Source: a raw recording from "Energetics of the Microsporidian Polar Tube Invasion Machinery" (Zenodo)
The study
The authors film live spores of the microsporidian Anncaliia algerae in a germination (polar tube firing) assay. The polar tube is the parasite's invasion apparatus. Spores are placed in media with 0, 0.5, 1, 2, 3 or 4% methylcellulose, which raises the viscosity around them, to study the energetics of the process.

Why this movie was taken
It is one of many single-spore recordings made to compare viscosities; this is spore 7 at 2% (0% is the control). There is one greyscale transmitted-light channel with no fluorescent marker; the exact contrast method is uncertain. Brightness reflects refraction and focus. The field is 29.4 by 53.5 µm at 0.1524 µm per pixel; 201 frames, 7.59 ms apart (about 132 per second), cover 1.52 s. Even spacing is assumed because some file timestamps are irregular. Time 0 is only the clip start; the trigger, its timing and the temperature are unknown. The authors cropped the clip in space and time around one spore, and other spores or tubes may be in view. Light smoothing and a fixed contrast curve boost faint detail. Anything out of focus or outside the crop may be missed.

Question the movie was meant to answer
What do the spore and its polar tube do in 2% methylcellulose, and, if there is movement, when, how fast and how far?

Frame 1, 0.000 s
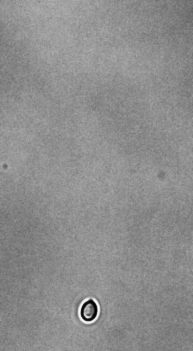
This single *Anncaliia algerae* spore is dormant or primed, and it has not fired: its wall is unbroken and no polar tube extends into the medium around it. The spore is a tough chitin-and-protein shell around an infectious sporoplasm, a posterior vacuole and a long polar tube. Other work shows the tube coiled beneath the wall and fixed at the anterior pole by the anchoring disc. On germination, pressure is thought to build inside the spore, probably through water influx and swelling of the posterior vacuole. The wall then breaches at its thin apex, and the tube shoots out, probably by turning inside out, to many times the spore's length within about a second. The cargo, including the nuclei, is then squeezed through this narrow tube toward a host cell.

Methylcellulose at 2% thickens the surroundings, so the experiment asks how external drag affects the speed and reach of firing, and hence where energy is dissipated.

Here the egg-shaped spore, roughly 3.5–4 µm long, refracts strongly, as expected of dense, packed contents. Its tapered end is probably the anterior, exit pole. The darker patch near the rounded end could belong to the posterior vacuole region, but unlabelled contrast cannot resolve the coils or identify organelles.

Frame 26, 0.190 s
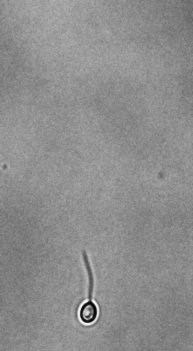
The spore has germinated: its polar tube is firing through the tapered pole, confirming this as the anterior exit. A short stub breaches the apex between 0.061 and 0.091 s and creeps to only about 1 µm by 0.129 s. Extension then accelerates abruptly, reaching about 4 µm at 0.160 s and 7.5–8 µm at 0.190 s, or roughly 100–120 µm/s. The slow start probably reflects the apex and anchoring disc yielding before the pressurised contents can drive the tube out freely.

The tube already bends, so it is a flexible filament; if it everts as thought, new tube emerges at the advancing tip, but this contrast cannot show that. The spore shifts back by about 0.2 µm, perhaps recoiling against viscous drag. Its wall keeps its shape while its interior pattern changes, brightening centrally, consistent with tube unloading or vacuole expansion, although a focus change could contribute. No cargo is visible leaving yet.

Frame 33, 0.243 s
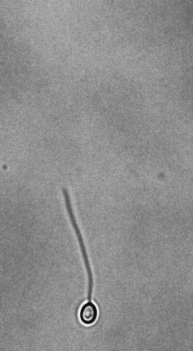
The polar tube is now in its fast phase, growing from about 8 to 18 µm in 53 ms. That averages roughly 190 µm/s, faster than at launch, with uneven frame-to-frame steps but no sustained slowing, so the pressure drive appears well maintained. The tube already spans four to five spore lengths despite the methylcellulose.

The bend near the spore stays almost in place while the tip pulls away, so length is added at the far end rather than by the whole tube sliding outward. This supports eversion and revises my earlier caution that the contrast could not reveal tip growth. If so, the outer wall already laid down barely moves through the medium, leaving external drag mainly near the tip, while friction is probably substantial where uneverted tube and fluid slide inside.

The spore keeps its wall shape but goes on backing away from the tip, by about another 0.14 µm, so its recoil continues at roughly the pace it had during launch. Its interior changes only subtly, and no cargo is visible emerging.

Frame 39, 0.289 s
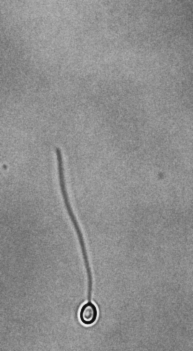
The polar tube is still growing, but its fast phase is now fading: it lengthens from about 18 to 24 µm, with the tip advancing at about 150–165 µm/s until 0.274 s, then slowing to roughly 120 and finally 75 µm/s. The stored pressure may be dropping, or friction may be rising as fluid and uneverted tube slide through a longer conduit. Drag from methylcellulose acting mainly at an everting tip should not increase much with length, so it explains the slowdown less readily. Tilting out of the focal plane could also shorten the apparent steps.

The existing shaft stays in place while the tip lays down a second, gentle bend, further supporting growth by eversion. *A. algerae* tubes in other recordings often reach several tens of micrometres, so this may be a pause rather than the end.

The spore holds its position and shape. Its central contrast softens slightly, but no cargo is visible emerging.

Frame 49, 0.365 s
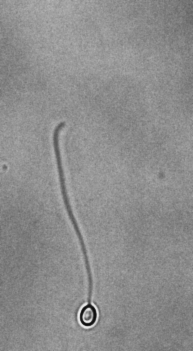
The polar tube keeps firing, but it has entered a slower, steadier phase: it lengthens from about 24 to 28.5–29 µm in 76 ms, averaging roughly 60 µm/s, about a third of its earlier peak. Because it does not stop, the spore probably still supplies pressure, though less is left to overcome friction inside the longer tube.

From about 0.342 s the tip veers sharply and lays down a hook, while the older bends behind it largely keep their shape. This again fits growth by eversion at the tip. The turn could come from uneven eversion, local resistance or buckling under compression.

The spore backs away from the tip by about 0.3 µm while nearby particles barely move, so this is not stage drift. Resistance at the tip is probably transmitted backward through the stiff shaft, so the spore is not a fixed anchor. Its wall and interior change little, and no cargo is visible emerging.

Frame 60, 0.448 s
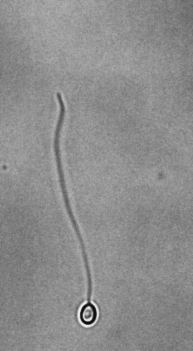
The polar tube is still being driven out, reaching about 32–33 µm. It adds roughly 4 µm in 83 ms, averaging about 50 µm/s, so the decline is levelling off rather than ending in arrest. Tip travel even quickens from about 40 to 75 µm/s, although part of this comes from the hook unbending and some may come from the dark, blunt tip tilting back into the focal plane. It therefore need not mean that pressure has risen.

The hook opens forward, and from about 0.410 s the tip veers the opposite way. The newest tube is thus still pliable and reshaped by load, while the older shaft largely keeps its course.

The spore moves about 0.2 µm back toward the tip while nearby particles stay put, reversing most of its earlier retreat. Probably, compression along the tube eased as the hook straightened, strengthening the idea that the shaft transmits tip resistance.

The spore wall keeps its shape, and no cargo is visible emerging. The darker tip alone is not evidence of it.

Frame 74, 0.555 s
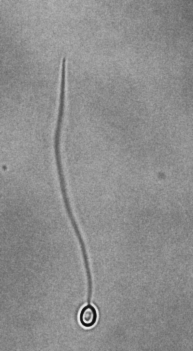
The polar tube is still everting, but its drive is weakening: it adds about 5 µm to reach roughly 38 µm, about ten spore lengths. Tip advance falls from about 90 µm/s just after 0.448 s to 50–65 µm/s mid-interval and 25–35 µm/s by the end. Falling spore pressure and internal friction along a longer tube could both explain this. The tip also looks thinner, so tilt out of focus may hide some growth.

The tip veers to one side again, then the newest stretch straightens by 0.540 s while the older bend behind it stays almost in place. Young tube thus remains pliable, and its straightening contributes some of the tip's travel.

The spore jumps back about 0.2 µm by 0.463 s, drifts forward again until about 0.524 s, then jumps back by about 0.35 µm, mostly within 25 ms, while particles stay put. Both jumps come as the young tube straightens, which weakens my link between forward spore movement and hook opening. Straightening frees less than 0.1–0.15 µm of length, too little to push the spore this far, so a sudden change in tip load is a likelier guess. The wall keeps its shape, and no cargo is visible emerging.

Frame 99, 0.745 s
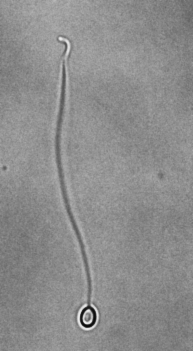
The polar tube is still extending, but slowly and partly in depth: its visible path reaches about 42 µm. The roughly 4 µm gained in 190 ms averages just over 20 µm/s, a minimum because the camera sees only a projection. Declining pressure and rising internal friction remain plausible causes.

The tip advances and veers sideways until 0.616 s, then appears as a compact bright point at 0.654 s while barely moving forward. By 0.745 s this point has opened into a tube-width hook. The tip was therefore probably growing nearly along the viewing axis, with the dark-to-bright switch marking a change in focal depth. This supports the earlier suspicion of tilt and argues against the spot being emerging cargo.

The hook enlarges and its end swings back across the shaft line, so the young tube remains pliable, while the older shaft shifts only slightly. The spore retreats another 0.2 µm or so, probably under load from the tip. Its interior contrast fades, but no cargo release is visible.

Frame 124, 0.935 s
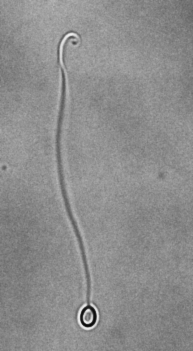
The polar tube is still extending, but barely: its visible path grows from about 42 to 45 µm in 190 ms, averaging roughly 15 µm/s, less than a tenth of the peak rate. This is a lower limit because the young end is curling through depth. The spore's drive is probably nearly spent or balanced by internal friction.

Most of the gain is taken up by curling rather than forward reach. The hook sharpens into a corner by 0.806 s while its free end fades. The end then folds across, crossing to the opposite side of the shaft by 0.874 s, and curls back on itself by 0.935 s. Its switch to dark contrast suggests another change in depth, so the apparent fold is probably a three-dimensional loop. Extruded *A. algerae* tubes are known to end in a J-shaped hook (PMC10468886), so the curl may belong to the terminal segment itself; buckling against the thick medium is possible but not needed to explain it.

A small kink also develops where the curl joins the shaft, while the older tube holds its course. The spore shifts only about 0.1 µm, near the detection limit. The light and dark regions of its interior fade almost to an even tone, which could be contents rearranging or a focus change. No cargo is visible emerging.

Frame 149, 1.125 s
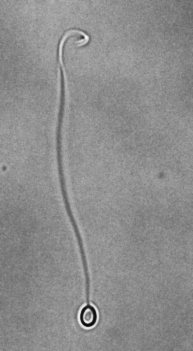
The polar tube keeps lengthening in a slow creep: its visible path grows from about 45 to 48 µm in 190 ms, again averaging roughly 15 µm/s. Because this pace has not dropped further, "nearly spent" was probably too strong, and a small residual pressure may still be driving eversion. However, a loop rotating out of depth could account for part of the gain.

The curl's dark point persists to 0.965 s, fades by 0.996 s and opens into a bright tube end by 1.034 s. It was therefore probably tube seen nearly end-on, not cargo. The end then turns back toward the shaft and, by 1.125 s, splits into blurred lines, probably as it leaves the focal plane.

Meanwhile, the arch widens: its far side swings about 1.5 µm outward and its crown rises by less than 0.5 µm, while the limb joined to the shaft moves only about 0.15 µm. The added length is thus taken up by a broader curl anchored on a steady shaft, with little net forward reach. The shaft and spore shift only about 0.1–0.2 µm, and no cargo is visible emerging.

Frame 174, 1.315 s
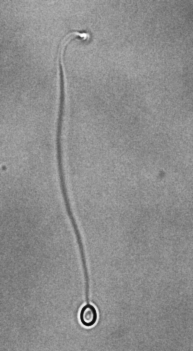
The polar tube shows no further measurable lengthening: its visible path shortens from about 48 to 45–46 µm as the free end disappears into a compact bright point. Extension may have stopped, which would fit the static phase that other work places between tube elongation and cargo release (PMC10381864), or the young end may still be growing or turning along the viewing axis. The residual pressure I suggested for the earlier creep is therefore unconfirmed.

The backward-turning end shortens by 1.186 s, and the bright point then persists with small changes in shape. Meanwhile, the arch fades and its crown lowers by about 0.3 µm, so the curl is probably relaxing or rotating through depth. Its earlier return from a compact spot to tube favours an end-on loop again. Emerging sporoplasm is possible, but no rounded, steadily growing droplet confirms it.

The older shaft keeps its course and contrast, showing that it does not retract. The spore shifts only about 0.1 µm toward the tube, near the detection limit, and its wall stays intact. Inside, the posterior half brightens while the anterior half stays darker, as might follow if contents were pushed toward the exit, although focus could also do this. Cargo transfer remains unresolved.

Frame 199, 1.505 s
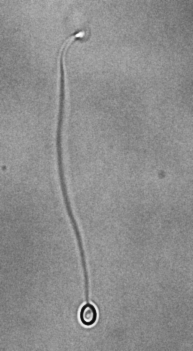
The polar tube shows no further measurable in-plane lengthening: the visible path shortens by about 1 µm, to roughly 44–45 µm, as the curl at its young end relaxes. The bright point slides about 0.8 µm back toward the shaft line and slightly forward, and the arch opens into a gentler bend, while the older shaft holds its course. The spore drifts only about 0.1 µm toward the tube, perhaps as compression along the shaft eases.

From about 1.34 s a faint, blurred patch emerges beside the bright point. It grows outward to about 2–3 µm across by 1.49 s, its centre moving roughly 1 µm farther from the tube. It is probably out-of-focus tube continuing past the end-on bend, so eversion may still be proceeding in depth; in another spore at 2%, a similar blur later sharpened into curled tube. Emerging sporoplasm is an alternative, since the patch is rounded and growing. Against it, the patch has no sharp edge and the shaft keeps its full contrast, whereas in an unthickened control spore the shaft's contrast fell by about half as a sharp droplet formed.

The spore has thus fired to a visible maximum near 48 µm, mostly within half a second, peaking at about 190 µm/s. The true end of extension and cargo delivery remain unresolved.

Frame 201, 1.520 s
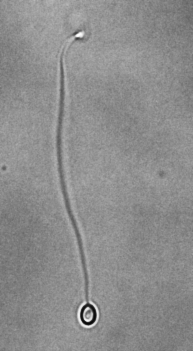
The spore and its polar tube do not change measurably over these last 15 ms: the visible path stays near 44–45 µm, and the older shaft, end-on bend and spore all hold position. This does not prove that eversion has stopped, because the earlier creep of about 15 µm/s would add only about 0.2 µm here, close to the detection limit, and growth along the viewing axis would be missed.

The faint patch beyond the bend persists without a sharp edge, and two frames are too few to tell whether it is still growing. Out-of-focus tube remains somewhat more likely than emerging sporoplasm, because the shaft has not lost contrast as it might if its contents had drained, though neither is confirmed. The fired tube keeps its shape and does not recoil into the spore, consistent with an everted tube that stays in place as a conduit. The spore wall remains intact, and the interior gives no clear sign that the cargo has left, so delivery remains unresolved when the clip ends.

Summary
An *Anncaliia algerae* spore infects by firing a polar tube through its anterior apex, making a conduit for the sporoplasm. Other work suggests that internal pressure drives the tube out as it everts. Here the unfired spore breached between 0.061 and 0.091 s, and its stub reached only about 1 µm by 0.129 s. Extension then accelerated, averaging about 190 µm/s between 0.190 and 0.243 s. It slowed from about 0.274 s, with the tube near 24 µm at 0.289 s and 38 µm at 0.555 s. Falling pressure or growing internal friction probably explains the slowing. Older bends largely stayed in place while the tip advanced, which supports eversion. Later the young end hooked and curled partly through depth, creeping at about 15 µm/s to a visible maximum near 48 µm at 1.125 s. The visible path then shortened to 44–45 µm, probably through curling out of focus, while the older shaft stayed extended. From about 1.34 s a blurred patch grew beyond the curl; it is probably out-of-focus tube, and no cargo exit was confirmed.

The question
The movie answers partly. It clearly shows the spore firing in 2% methylcellulose, with first emergence at 0.061–0.091 s, the slow start to 0.129 s, and the fastest growth at 0.190–0.243 s (about 190 µm/s; up to 300 µm/s is reported for this species, PMC10468886). Frames at 0.289, 0.555 and 1.125 s show the tube at about 24, 38 and 48 µm; straight-line reach was about 41 µm at 1.125 s. These lengths are projections, so the later speeds and final length are minimum values. The spore itself retreated about 0.8 µm by 0.555 s and 0.94 µm by 0.65 s, partly in sudden jumps, then recovered about 0.35 µm by the end. Frames from 1.125 to 1.520 s cannot show whether eversion ended or cargo emerged; the shaft kept its contrast, whereas a 0% control spore's shaft lost about half of its contrast at release, about 2 s after emergence. That control's tip advanced at about 145 µm/s over some 40 µm, so this spore's peak was no slower, but one spore of each cannot show what the viscosity changed.

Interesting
1. The spore outline stays nearly constant (within a few percent) between 0.000 and 1.520 s. Water entry or vacuole swelling may replace the expelled volume, so elastic shrinkage of the wall may contribute little. I am confident of the outline but unsure of the cause. Three-dimensional volume imaging during osmotic shifts would test this.

2. The darker interior patch lies near the rounded posterior end at first; the contrast flattens by about 0.935 s, then the posterior brightens and the dark patch lies toward the anterior by 1.520 s. Contents may be shifting toward the exit as the vacuole expands. Confidence is low, because focus or rotation could mimic this. Labelling the nuclei and vacuole membrane during firing would separate these explanations.

3. The young end hooks and curls while the older shaft largely holds its course. A J-shaped terminal hook is known in this species (PMC10468886), and a 0% control tube also curls near its end, so thick medium is not needed. The terminal segment may be built differently, new tube may stiffen after eversion, or the tip may buckle as drive falls. I am fairly confident of the contrast in behaviour, less so of its cause. Fast three-dimensional imaging across viscosities, with bending of tube segments by optical tweezers at set ages, would test it.

